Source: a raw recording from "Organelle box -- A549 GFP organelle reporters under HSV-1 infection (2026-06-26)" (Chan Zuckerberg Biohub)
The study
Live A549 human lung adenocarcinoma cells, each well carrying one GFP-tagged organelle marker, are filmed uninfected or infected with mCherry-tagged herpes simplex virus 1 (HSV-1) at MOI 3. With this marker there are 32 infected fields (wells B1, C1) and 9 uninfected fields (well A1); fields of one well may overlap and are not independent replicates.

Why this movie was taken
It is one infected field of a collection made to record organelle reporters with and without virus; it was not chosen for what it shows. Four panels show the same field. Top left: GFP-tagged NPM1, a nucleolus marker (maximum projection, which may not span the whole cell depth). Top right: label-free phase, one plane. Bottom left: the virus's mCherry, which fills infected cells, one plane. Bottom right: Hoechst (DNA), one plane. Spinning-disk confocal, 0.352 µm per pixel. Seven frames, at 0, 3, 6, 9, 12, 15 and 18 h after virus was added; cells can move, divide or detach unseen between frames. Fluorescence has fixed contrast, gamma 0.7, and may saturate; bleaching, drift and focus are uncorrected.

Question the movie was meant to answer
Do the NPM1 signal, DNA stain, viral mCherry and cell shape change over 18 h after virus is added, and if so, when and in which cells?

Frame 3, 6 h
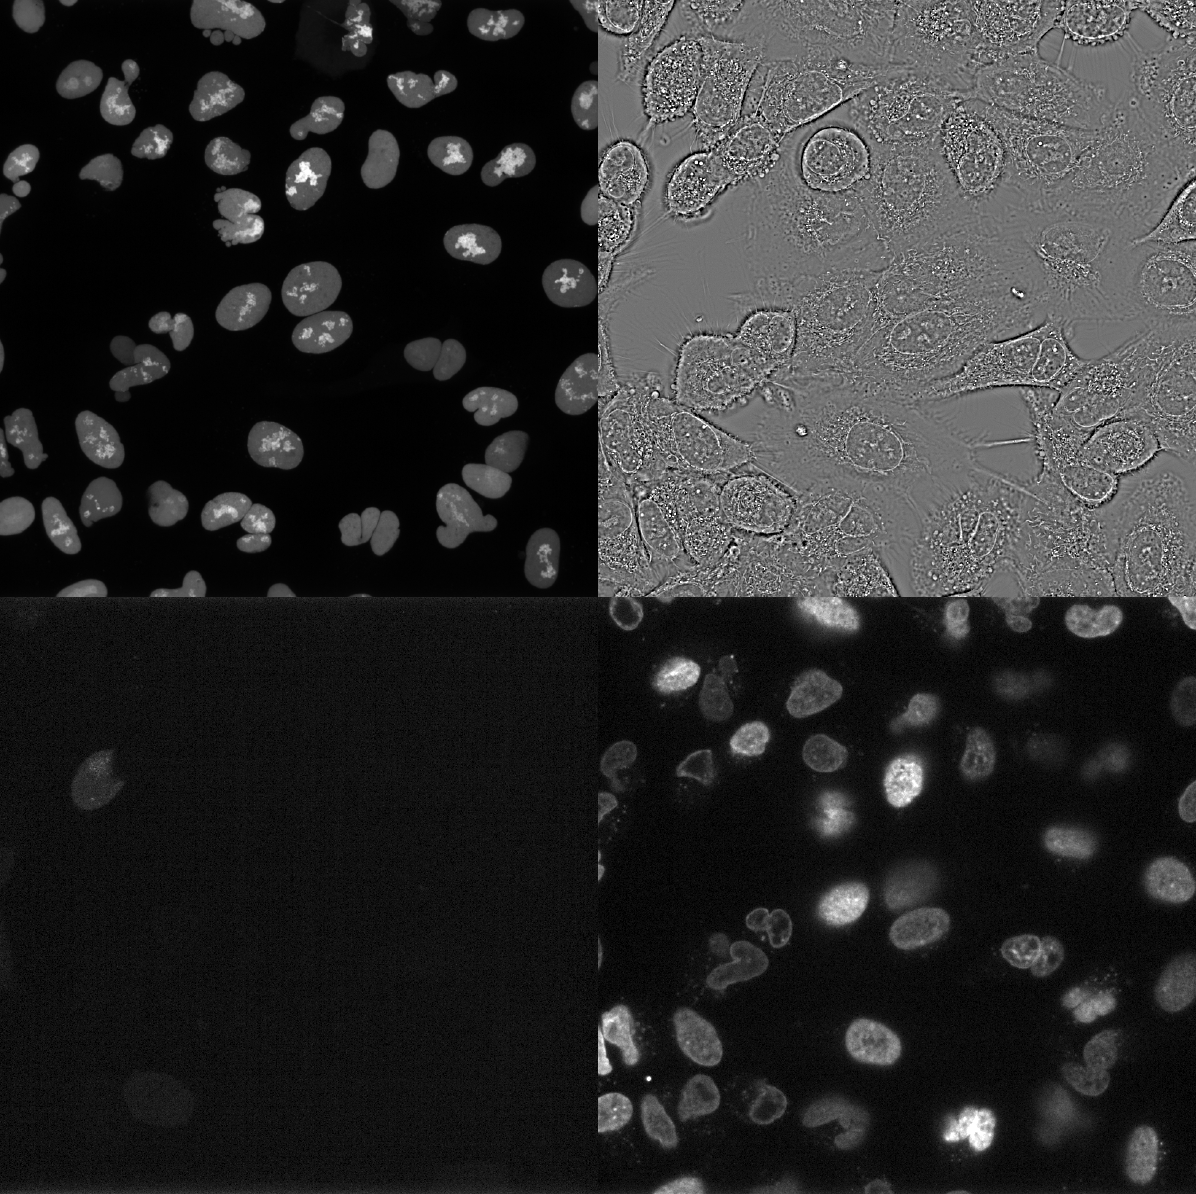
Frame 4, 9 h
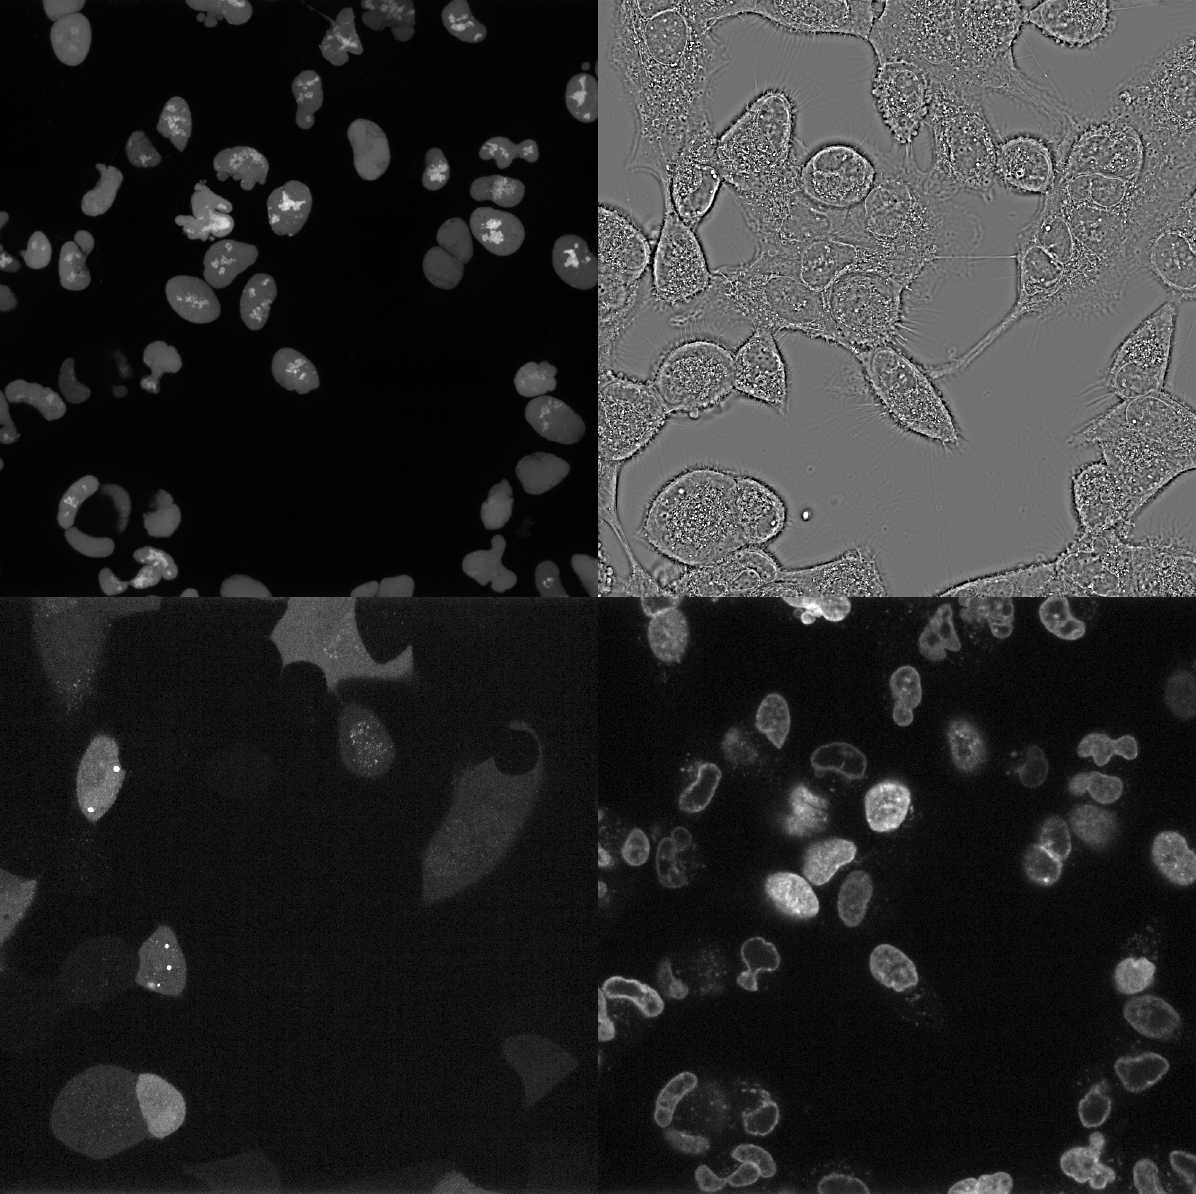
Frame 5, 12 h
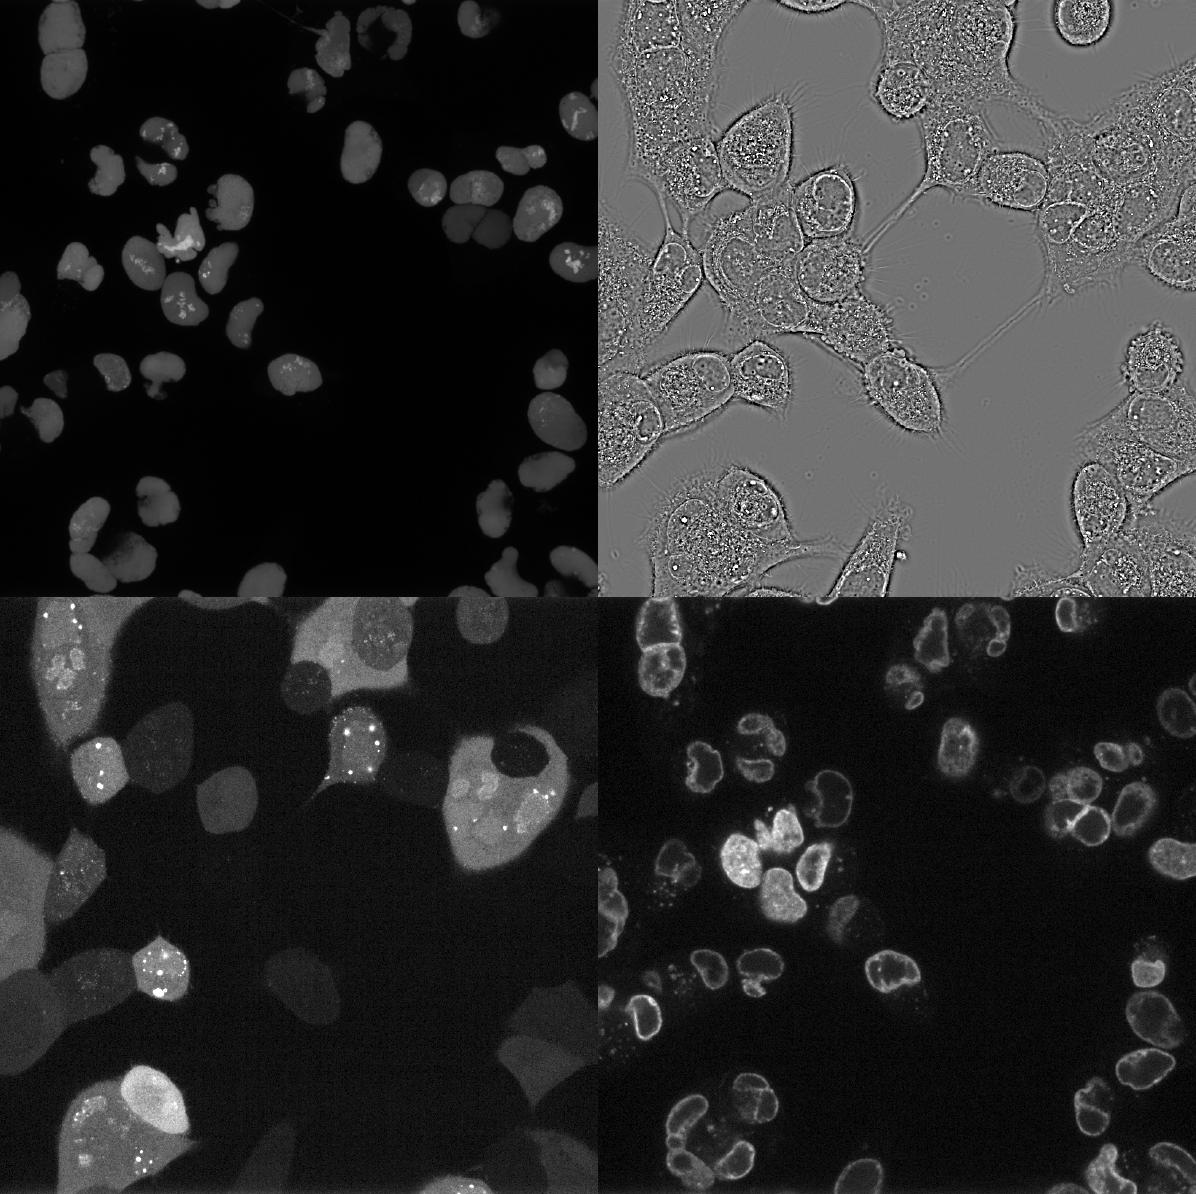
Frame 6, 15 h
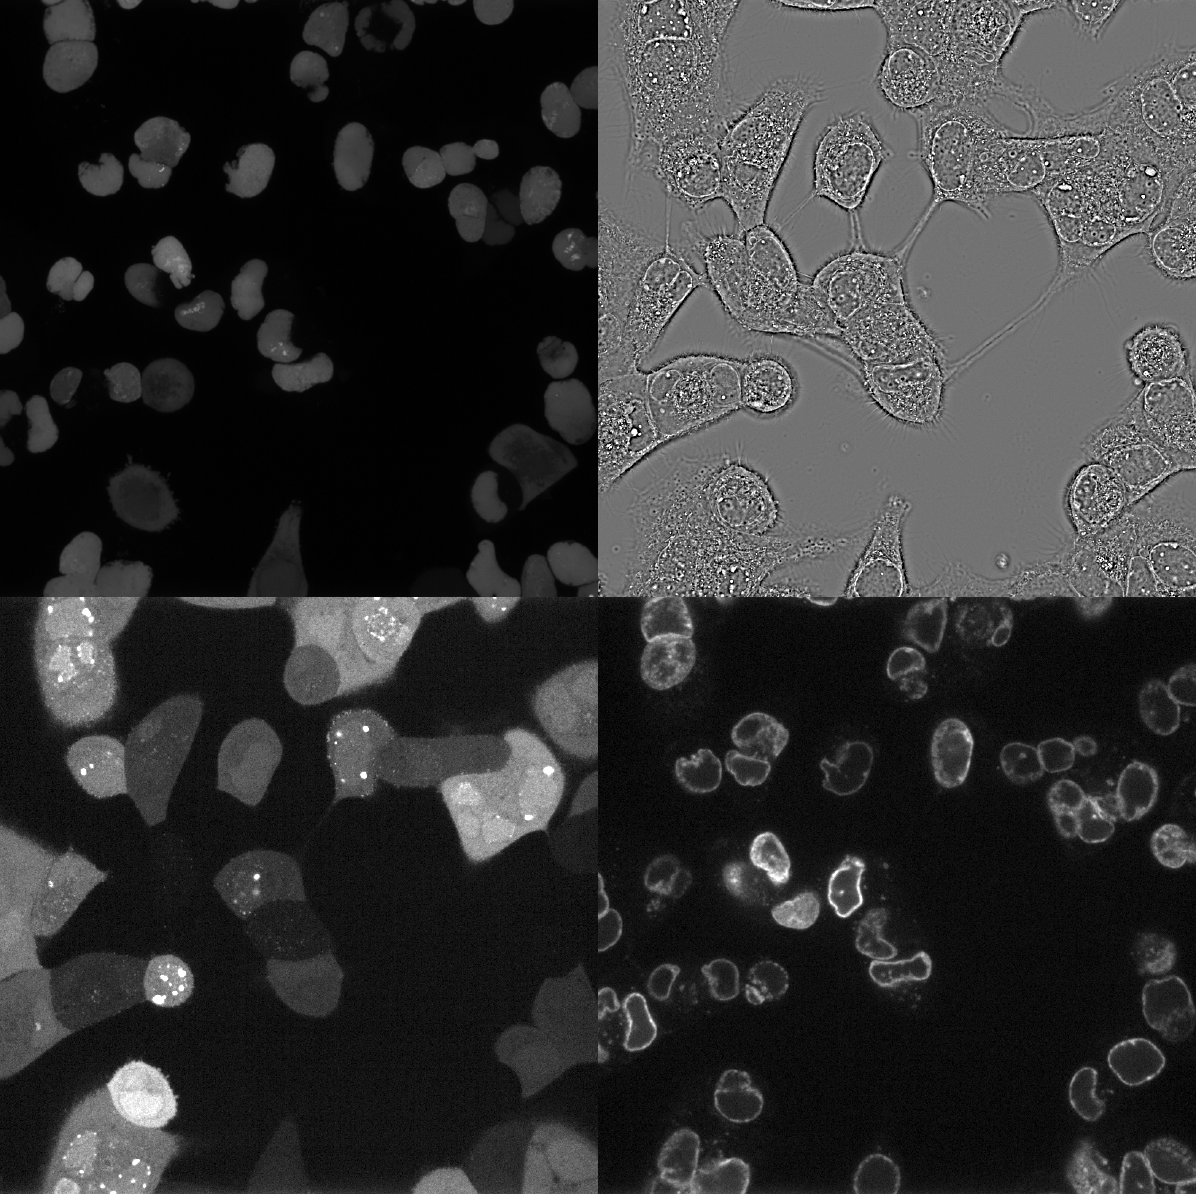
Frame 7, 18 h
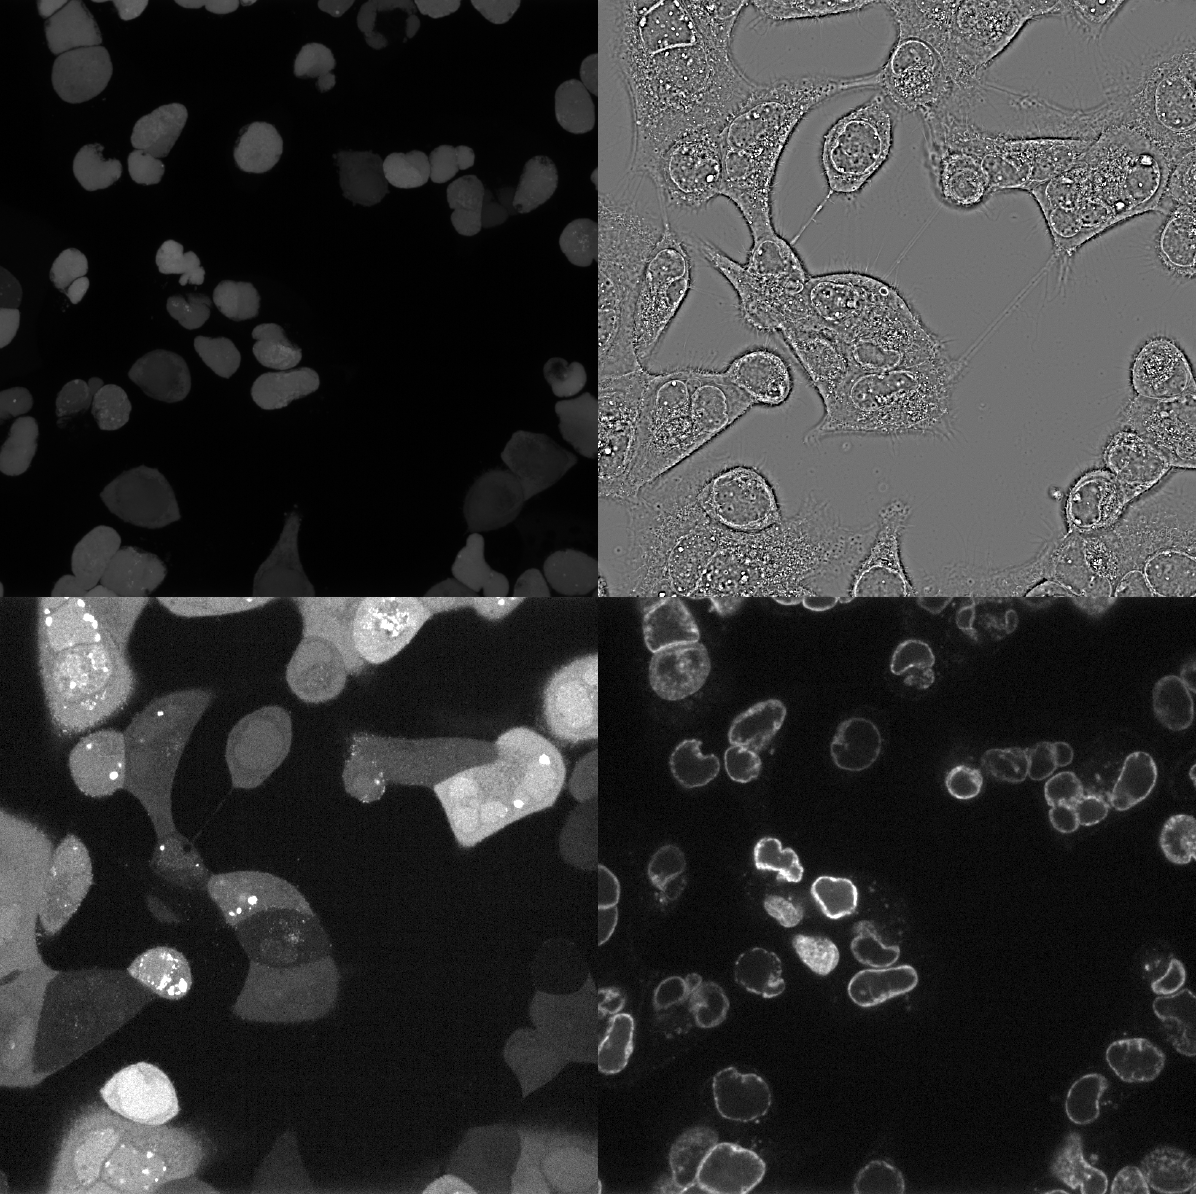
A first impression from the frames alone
NPM1 leaves the nucleus in cells with bright, faint or undetectable mCherry. NPM1 confined to nuclei at 12 h fills whole cells at 15 h in four cells, and in more by 18 h, while Hoechst still outlines a nucleus. Release spans the mCherry range, including a cell with none detectable, so visible viral protein load does not set its timing. The mCherry-negative cell had rimmed chromatin and dispersed NPM1 from 9 h, which suggests infection with poor reporter expression. Inference: envelope leakage, altered transport or an early death step.

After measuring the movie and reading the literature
Late herpes infection empties some nuclei of NPM1
By 18 hours after herpes simplex virus was added, 28 cells in four infected fields showed NPM1 spread through the cell instead of confined to the nucleus, in cells with strong, weak and, in one case, no clear viral reporter; why this happens was not tested.

What cannot be settled comes first. No NLS reporter, size standard, death marker or lamin image exists here, so the cause of NPM1 release is untested.

NPM1 normally sits in nucleoli with a weaker nucleoplasmic pool. In HSV-1-infected A549 cells it first spreads through the nucleus while DNA moves to the rim. Later, some cells lose it from the nucleus. In the main movie four cells are nuclear at 12 h and filled at 15 h, and two more follow by 18 h. Nuclear GFP falls about threefold in the four, and their nucleus/cytoplasm ratio ends near 1. Across four infected fields from two wells, 28 cells show whole-cell NPM1 at 18 h, chosen by eye. Two uninfected fields hold 77 retained objects at 18 h and no assessable release. Control cells with cell-wide GFP and visible chromatin were in or near division, but seven detections were cut by the image edge, including one object present from 12 to 18 h.

Reporter level does not separate released from retained cells at 18 h (28 against 145, AUC 0.55, P = 0.42). That is an absence of detected association at one time, not proof that viral load has no role. The reporter-negative case is one cell of 28. Its DNA is rimmed from 9 h, but poor reporter expression is inferred.

Two measurements complicate the reading. About 8 of 28 released cells have beaded, speckled or smeared DNA at 18 h, so the persistent outline is not general; death, envelope damage or focus could explain this. And in 5 of 10 measured cells GFP is lower in the nucleus than in the cytoplasm (0.53-0.84) while mCherry is higher in the nucleus (1.17-1.53), which equal mixing does not predict; the other five do not show it. GFP is a maximum projection and mCherry one plane, so that comparison is imperfect. Projection could not produce the release itself, since nuclear GFP drops within tracked cells.

Late failure of the nuclear barrier or of nuclear retention is the best fit, overlapping with early death. Reporter growth tends to slow in released cells (1.11 against 1.26, P = 0.03, seven cells), though some still gain mCherry. About four of 28 were caught partly released, so the loss can be graded.

The nearest opened paper shows dilated pores and nuclear material entering the cytoplasm in fixed HSV-1-infected cells; UL24-linked NPM1 dispersal is also known. What remains new is the live, single-cell release of NPM1. A directly relevant pore-gating study could not be read. I treat this as a new case of a known kind.

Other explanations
1. Early death step (about 40%, overlapping with the best explanation): for it, rounding, slower reporter growth, and altered Hoechst in about 8 of 28. Against it, cleanly rimmed nuclei in most scorable cells, retained proteins, and some cells still gaining mCherry (C1_1 0.36 to 0.47). No death marker.

2. Active export, lost import or cytoplasmic binding of NPM1 (about 20%): for it, GFP N/C below 1 in 5 of 10. Against it, the other 5 of 10, and recovery in B to 0.90 and D to 1.15 by 18 h.

3. Gross rupture (about 10-15%): for it, beaded or broken rims in some cells. Against it, closed rims in others, mCherry N/C in D unchanged (1.33 to 1.36), and intermediates. mCherry may cross pores anyway, so this is weak.

4. Mitosis (about 2%): released cells lack condensed chromosomes where Hoechst is readable and several last 3 h; control mitoses differ.

5. Imaging artefact (under 3% for the main cells): nuclear GFP falls about threefold in tracked cells; GFP is unsaturated at these frames. Maximum projection cannot empty a nucleus, though it can blur N/C and hide overlap.

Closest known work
Nearest opened: PMC6584977 (passages). HSV-1 in fixed Vero cells: electron microscopy shows dilated pores and nuclear material protruding into the cytoplasm, facilitated by Us3, and it reviews envelope breakdown in herpesvirus infection. Same: late nuclear-barrier impairment. Differs: capsids, not a host nuclear protein; fixed cells; no reporter comparison.

PMC3019417 (opened): HSV-1 UL24 redistributes B23/NPM1; nucleolin disperses throughout the nucleus and B23 is described as similar. Same: nucleolar loss. Differs: no whole-cell release, no live timing.

PMC4704560 (passages): NPM1 binds HSV-1 US11, a shuttling protein found in the cytoplasm; a possible route, but NPM1 stayed mainly nucleolar when US11 was overexpressed.

PMC10535440 (passages): at 18 h it tests UL24-mediated nucleolin dispersal, which its section heading says does not depend on UL24 shuttling.

Not read: Hofemeister & O'Hare 2008 on pore gating in HSV-infected cells, cited in PMC6584977 and possibly decisive. PMC6570482 seen as an abstract only.

Left as new: live single-cell whole-cell release of NPM1, with no reporter association detected at 18 h.

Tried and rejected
Automatic masks from filled Hoechst mis-segmented several cells; hand-placed discs replaced them, so N/C values depend on placement. Automatic mid-GFP detection also picked up dim intact nuclei and control mitoses, so the 28 were curated by eye; no percentage of cells is claimed, as GFP objects can merge nuclei. Not all 28 were traced back to a nuclear-only state. C's mCherry N/C is noisy (1.45, 1.53, 2.00). My first draft said a Hoechst outline persists in all cells and that all control cases were mitotic except one fragment; checks narrowed both.

